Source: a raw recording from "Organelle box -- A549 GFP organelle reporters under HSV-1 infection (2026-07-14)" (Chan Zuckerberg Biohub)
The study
Live A549 human lung adenocarcinoma cells, each well carrying one GFP-tagged organelle marker, are left uninfected or infected with mCherry-tagged herpes simplex virus 1 (HSV-1) at MOI 3 and imaged on a spinning-disk confocal every 3 hours.

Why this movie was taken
It is one of 32 infected fields (wells C6, D6) filmed with this marker; 17 uninfected fields (wells A6, B6) are the control. It was not chosen for what it shows and may be uneventful. Four panels show one field: top left, GFP-tagged ATP1B3 (plasma membrane marker), a maximum projection that may not span the cells' whole depth; top right, label-free phase, one plane; bottom left, the virus's mCherry, which fills infected cells, one plane; bottom right, Hoechst (DNA), one plane. There are six frames, at 0, 3, 6, 9, 12 and 15 h after virus was added; 0.351 µm per pixel. Cells can move, divide or detach unseen between frames. Fluorescence is shown at fixed contrast with gamma 0.7; the brightest parts can saturate. Bleaching, drift and focus are not corrected.

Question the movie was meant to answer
Do the ATP1B3 signal, cell shape, nuclei and viral mCherry signal change over 15 h after HSV-1 is added, and if so, when and in which cells?

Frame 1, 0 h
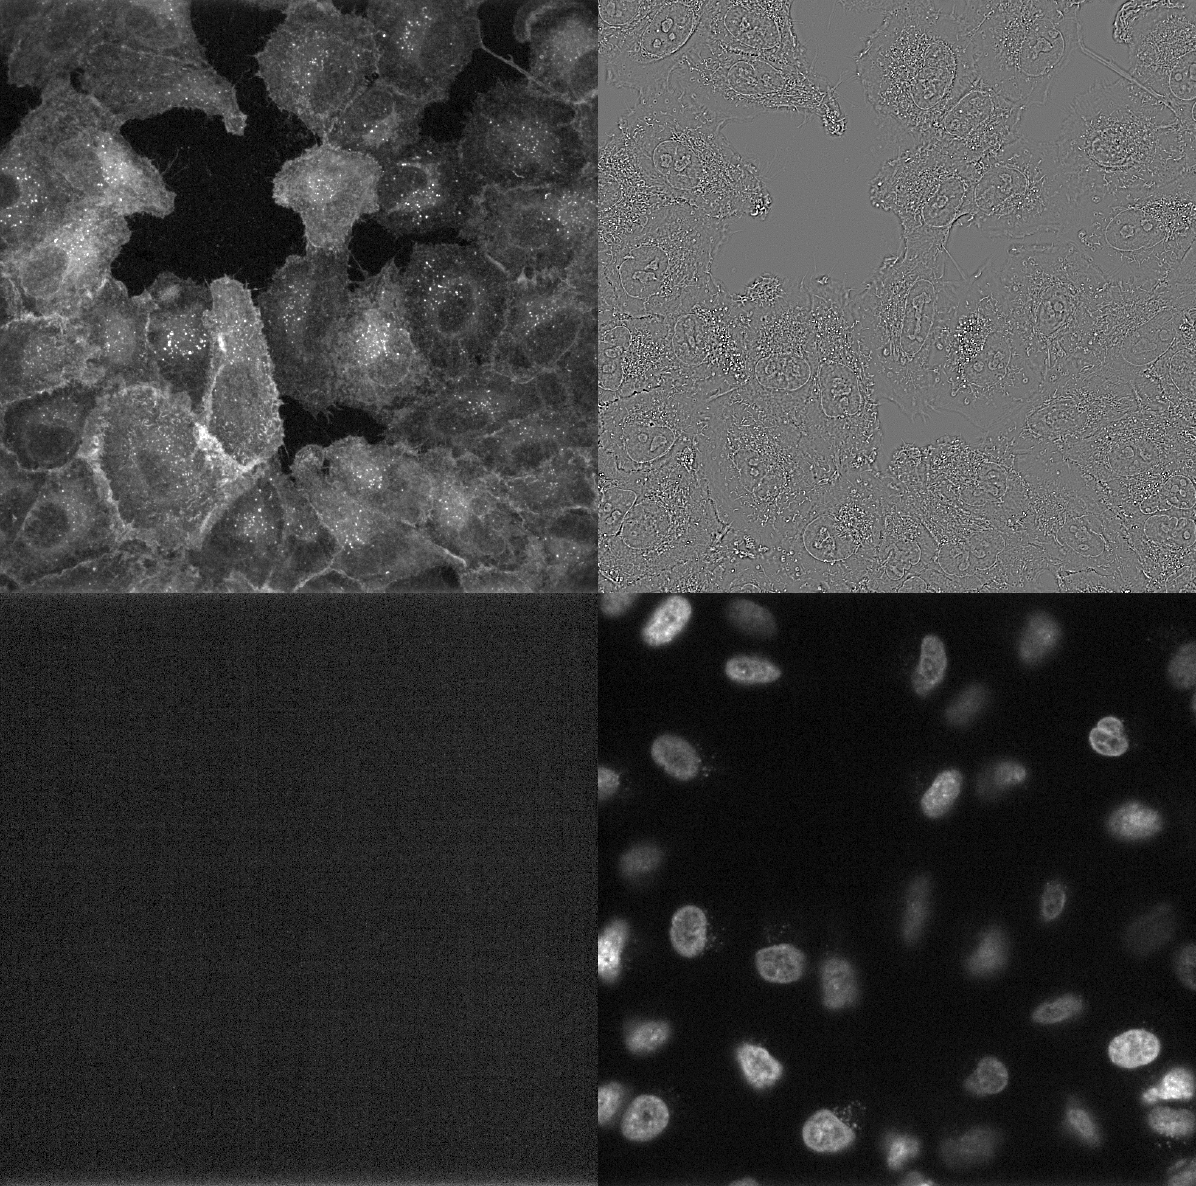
These A549 cells form a flat, nearly confluent lung epithelial sheet that still has its resting architecture, with no sign of viral gene expression. ATP1B3 is the β3 subunit of the Na⁺/K⁺-ATPase; β subunits help the catalytic α subunit fold and reach the surface, where the pump maintains the ion gradients that set cell volume and membrane potential. Here ATP1B3 outlines cell borders and fine protrusions at free edges, and is strongest where neighbours meet or overlap, as around the large cell beside the central gap. Bright puncta, often clustered near nuclei, are probably pump in transit through Golgi or endosomes, or in lysosomes. Expression differs between cells, so each is best compared with itself.

The cells are spread, with oval, textured nuclei and phase-visible nucleoli; one nucleus is deeply cleft, probably a pre-existing irregularity. Faint Hoechst specks beside a few nuclei are of uncertain origin.

In other work, HSV-1 fuses with the cell, sends capsids to nuclear pores, expresses genes within hours, then replicates DNA in nuclear compartments and often rounds the cell. Viral mCherry is at background everywhere, as expected before expression; this does not show which cells have taken up virus. At MOI 3, roughly 95% should receive an infectious particle if infection is random.

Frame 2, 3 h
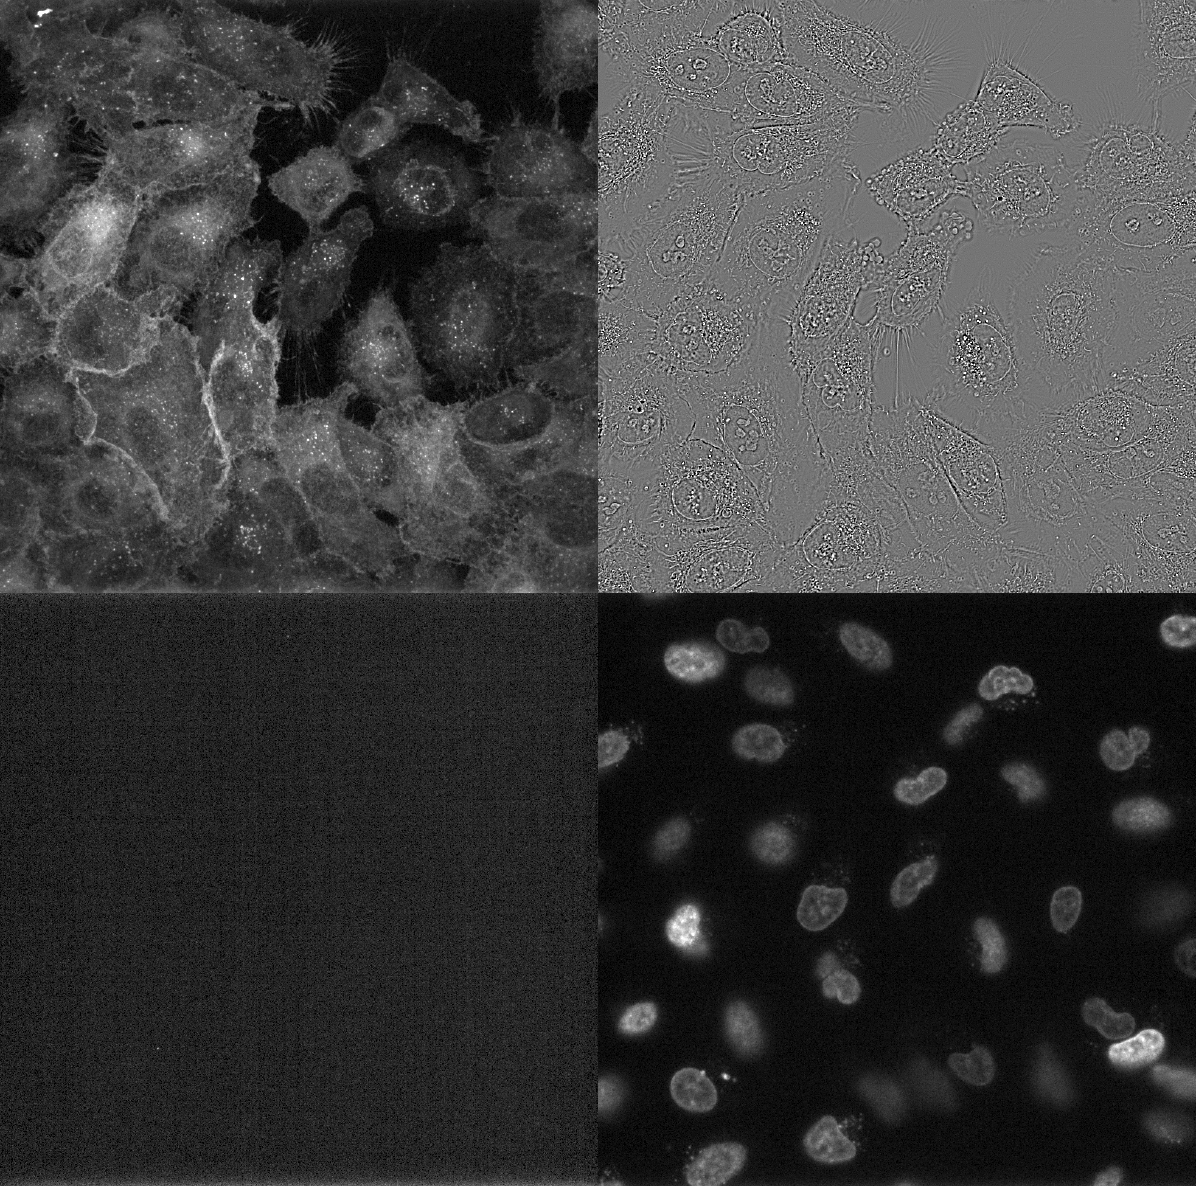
The sheet is rearranging, and viral gene expression is still undetectable. Cells from the left have filled much of the central gap, while cells across it have narrowed and pulled apart, opening new channels, so total cell cover has barely changed. Uninfected fields also crawl, but over these hours they gain cover and close their gaps; pulling apart may therefore be an early effect of infection, although this sheet began nearly full. One cell near the upper left has already rounded up, with a bilobed nucleus. Fine straight ATP1B3-lined strands trail from several free edges, notably below the narrowed central cell; they are probably retraction fibres, membrane tethers left on the substrate as an edge withdraws. Around the large cell, the broad, ragged ATP1B3 bands have become thin ridges along its contacts, so the pump is still at the surface.

More nuclei are now indented or lobed, beyond the one cleft at 0 h. About a fifth are affected, and uninfected fields show a similar share (roughly 10–30%) at this time, so this shape alone does not report infection; migration, cell tension or focus could produce it. Viral mCherry remains at background, so entry may have occurred, but reporter protein has not yet accumulated detectably.

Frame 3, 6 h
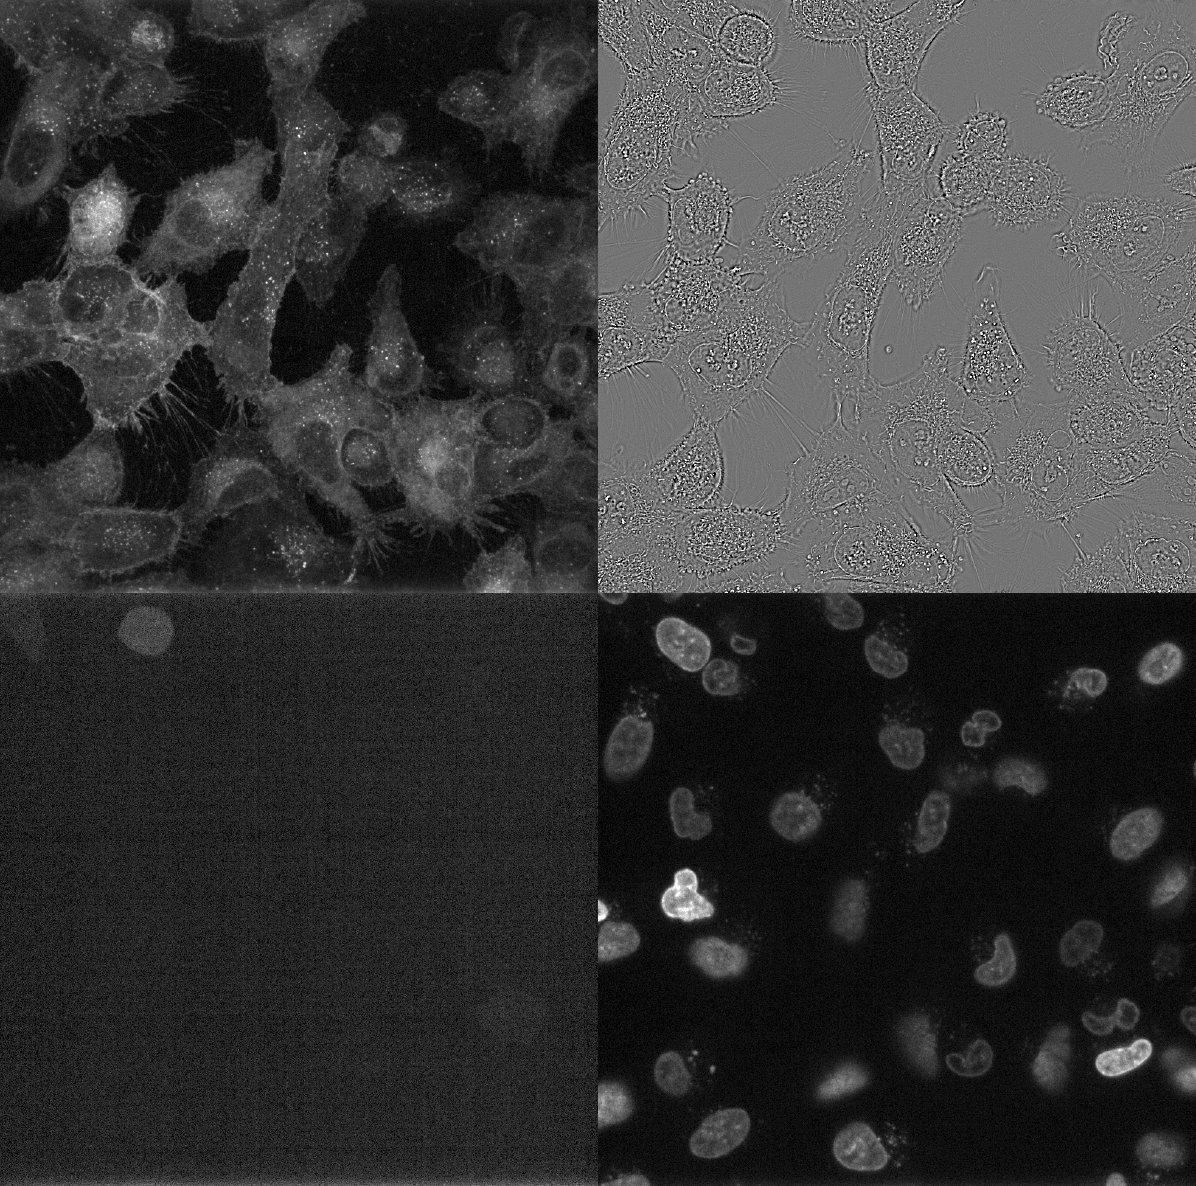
Viral gene expression has become detectable: HSV-1's mCherry now fills one rounded cell near the upper left, a neighbour at the corner is faintly positive, and an oval cell at lower right is barely above background. The brightest cell was already round at 3 h, so its shape changed before its reporter appeared. Its nucleus is a small, dim profile, which could reflect shrinkage or a section near the edge of a nucleus lifted by rounding. It already shows a Hoechst rim around a darker interior, as do the barely positive cell and a few mCherry-negative ones; uninfected fields show no such rims at this time, so viral replication may be starting to displace chromatin.

The sheet has broken into islands joined by narrow bridges. The large cell's group has pulled inward, leaving a fan of ATP1B3-lined retraction fibres across newly bare substrate, and most of the long bright contact ridges are gone. ATP1B3 still marks surfaces and remaining contacts, but signal over cell bodies has fallen by about 40% since 0 h, against 15–25% in uninfected fields, so cell separation and bleaching are unlikely to explain all of the loss. The compact cell above was already among the brightest at 3 h, so its brightness probably reflects higher expression as well as its shape.

More nuclei are crescent-shaped or lobed. Most retracting cells lack detectable mCherry, yet uninfected sheets filmed at the same intervals keep closing gaps, so early infection is the likelier cause, probably through altered adhesion and cytoskeleton before reporter accumulates.

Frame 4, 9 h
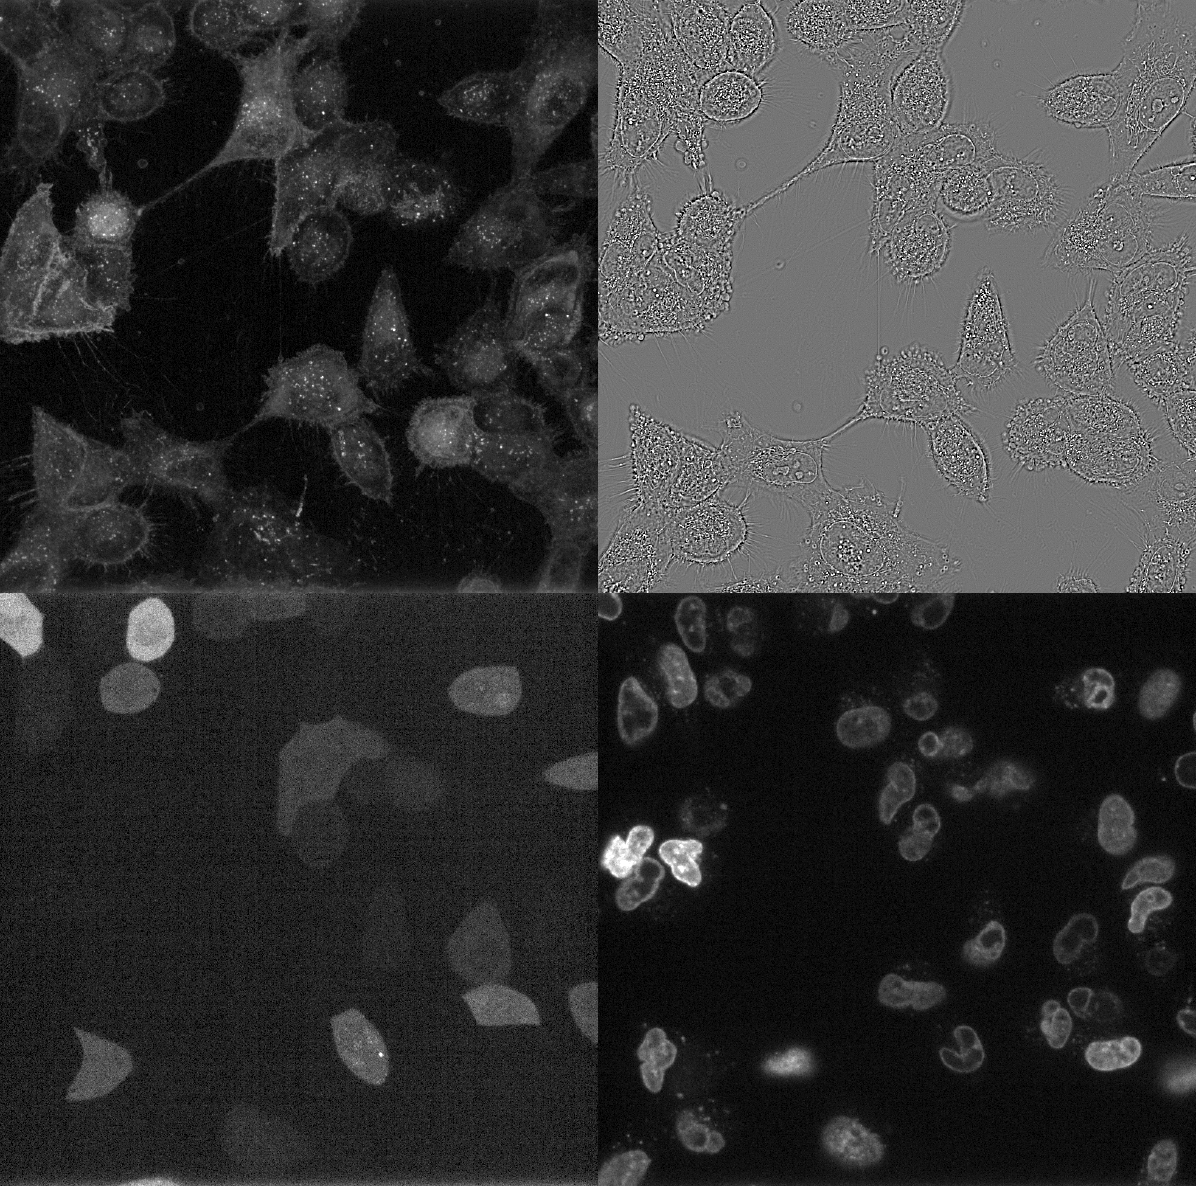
Viral gene expression is now spreading through the population asynchronously. The two cells that led at 6 h, at the upper-left corner and beside it, are much brighter in mCherry, and nearly twenty others span faint to moderate levels. Differences in infecting dose and in when each cell was infected probably set this spread; in Vero cells infected at MOI 5, onset of a viral mCherry reporter also varied by more than 3 h [PMC5671993].

Several mCherry-positive cells, including those at the upper right, right edge and lower centre, have nuclei with a bright Hoechst rim and a dark interior. This fits viral replication compartments pushing host chromatin outward, as known from other work [PMC6832731]. A similar nucleus sits in the mCherry-negative left cluster. Uninfected fields have lobed nuclei but not this hollow, rimmed form, so that cell is probably infected too, with its reporter still below detection.

The sheet has broken further into compact islands linked by long tethers, whereas uninfected sheets are now almost closed. The left cluster has contracted, and its ATP1B3 is concentrated along ridges and folded edges, yet it lacks mCherry, so retraction does not track reporter level. Elsewhere ATP1B3 puncta stand out against dimmer surfaces; such puncta were present from the start, so they mainly become conspicuous as the surface signal falls.

The leading cell's nucleus now looks larger, so its small 6 h profile was probably sectioning, not shrinkage.

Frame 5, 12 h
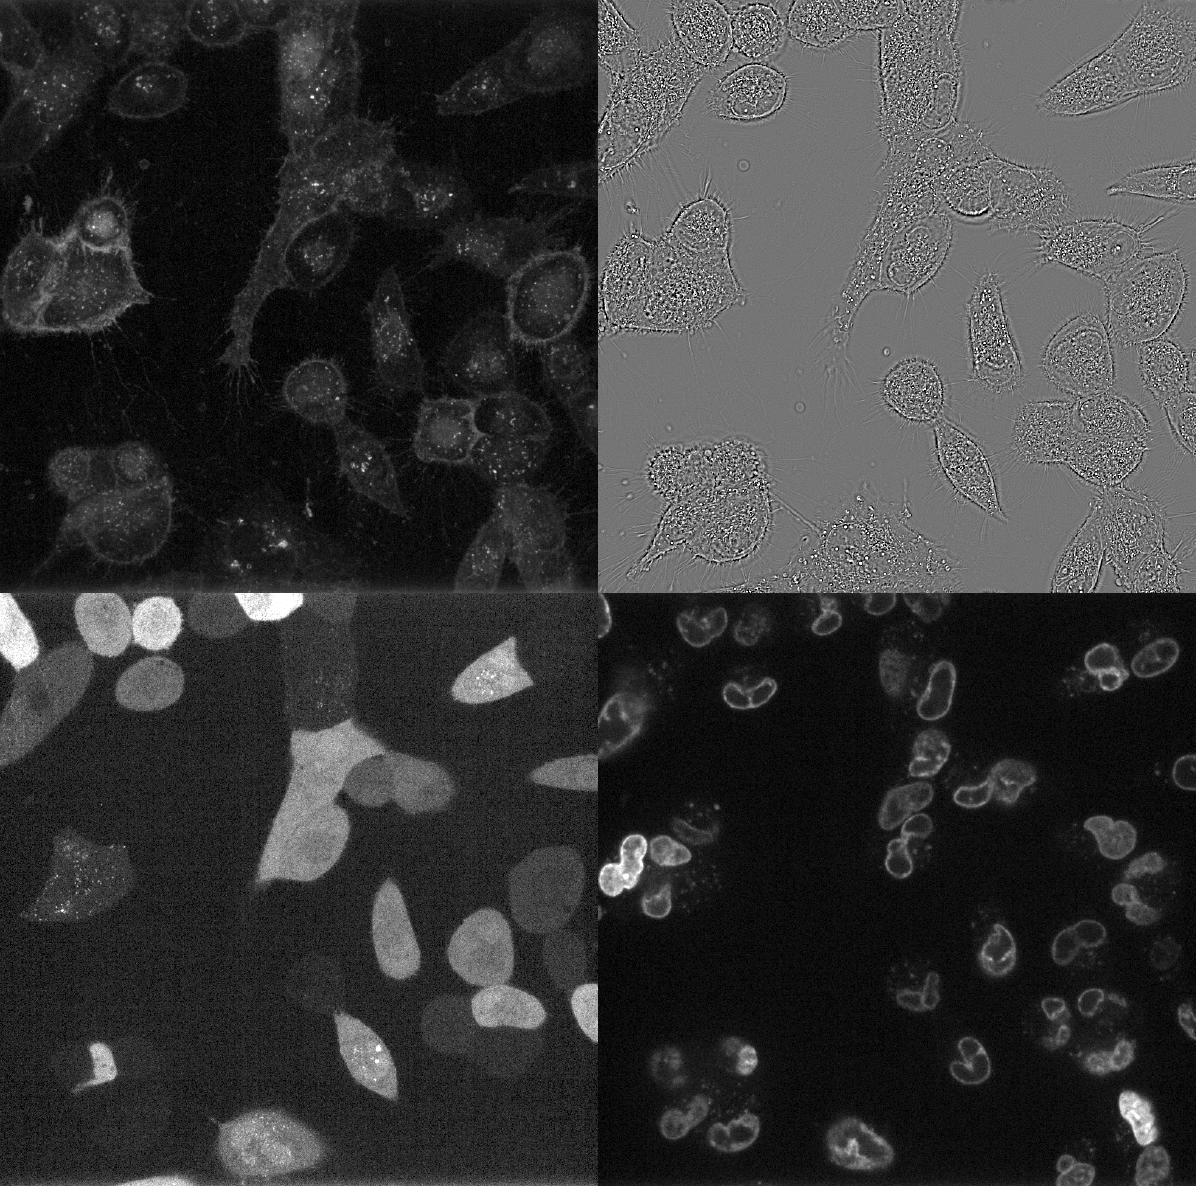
Viral gene expression has spread to most of the field. The central group went from faint to strongly mCherry-positive, and one cell of the left cluster is now weakly positive. A rimmed nucleus lies inside that cell and is probably the one seen at 9 h, so chromatin displacement, like contraction, can be visible before the reporter is. Rimmed nuclei have become common, about a third of those measured, and remain absent from uninfected fields.

The large flat cell at the bottom gives the clearest nuclear sequence: as its mCherry rose, its mottled nucleus became a Hoechst rim with bright interior fragments, fitting chromatin displaced by replication compartments. This cell has had ATP1B3 puncta beside its nucleus since 0 h; they are now fewer, and the largest cluster has grown from about 4 to 7 µm² while the surface stays dim, perhaps as endosomes or lysosomes fuse or gather. mCherry specks in the upper-right, lower-centre and left-cluster cells do not coincide with ATP1B3 puncta more often than chance. In the lower-centre cell the brightest specks lie inside the Hoechst-dark nucleus; the nature of the cytoplasmic specks elsewhere is unknown.

Shape responses differ. The lower-left group compacted around one strongly positive member while its other cells were barely positive, and a barely positive central cell rounded, yet a strongly positive cell extended a long ATP1B3-lined process across bare substrate. Reporter level still does not predict rounding.

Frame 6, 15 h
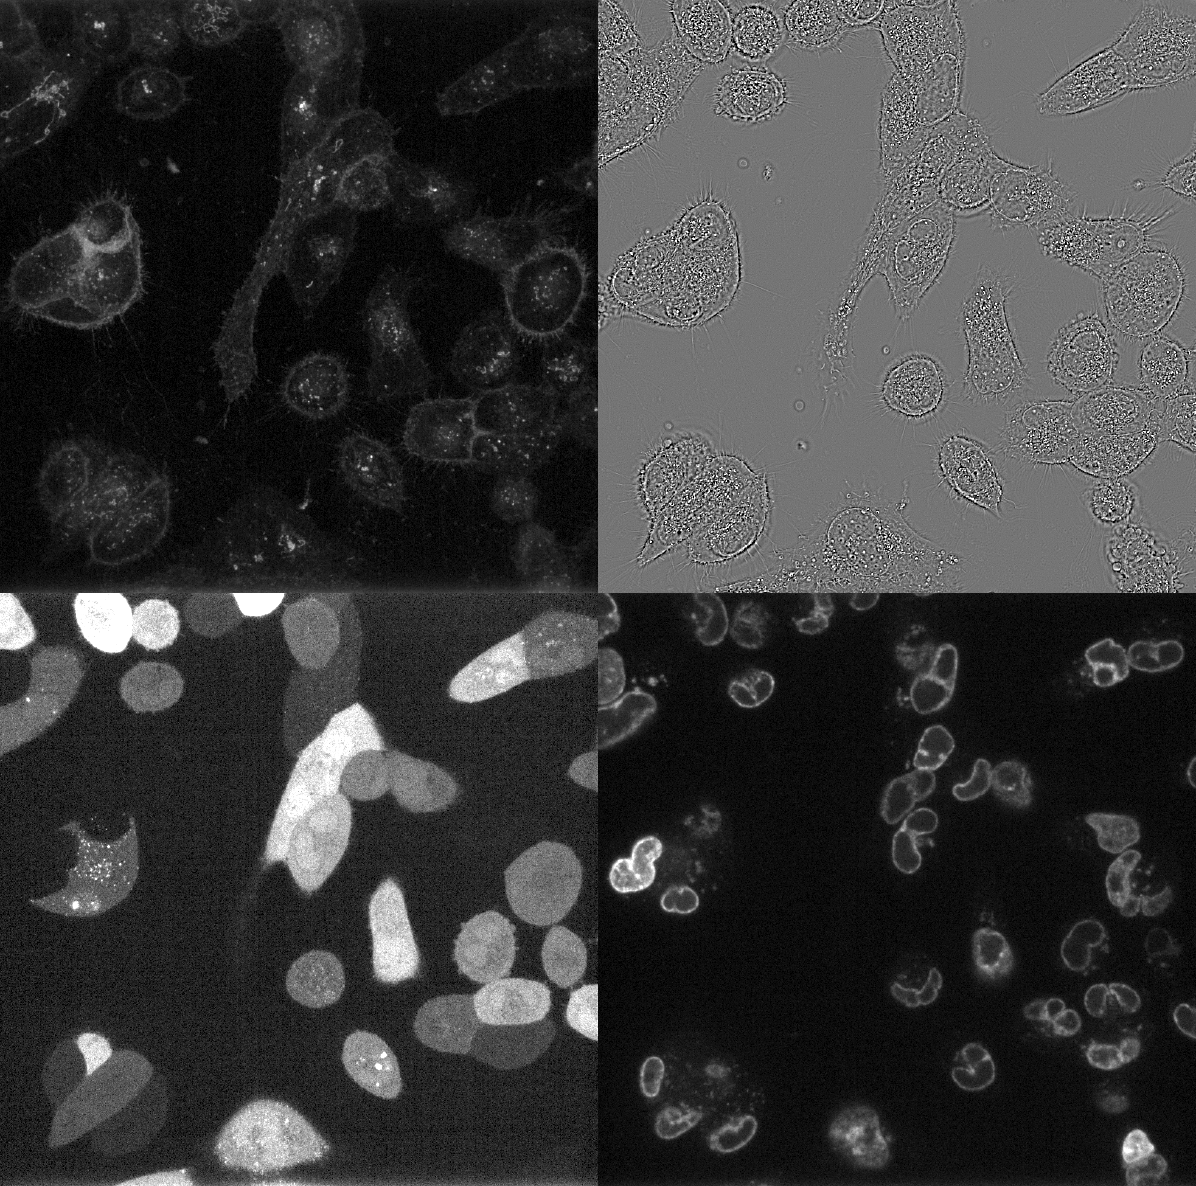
Infection is now deep into its expression phase, and late starters are catching up. The central round cell and the upper-right cell's partner, barely positive or negative at 12 h, are now clearly mCherry-positive, and the dim members of the lower-left group have brightened to very different levels around the one that was already positive. The round cell and those dim members compacted before their own reporter rose. Uninfected sheets filmed at the same intervals are confluent by now, so early infection, rather than imaging stress, is the likelier cause of mCherry-negative retraction. Two cells in the left cluster still lack clear mCherry.

In the central pair, mCherry is brightest in lobes that match rimmed, Hoechst-dark nuclear interiors. Soluble reporter probably fills nuclei where host chromatin has been pushed aside.

Rounding continues: the spindle cell shortened and lost its link to the round cell, and the lower-right cells contracted, but the long central process persists. ATP1B3 still marks surfaces and contacts, but signal over cell bodies is now only about a fifth of its 0 h level, against roughly half to three-quarters in uninfected fields, so infected cells have probably lost pump-marker protein beyond bleaching. In the upper-left cell its puncta gave way to bright strands beside the nucleus, possibly remodelled Golgi or endosomes, or membrane folds. Most cells retain mCherry and intact outlines, so widespread lysis has not begun.

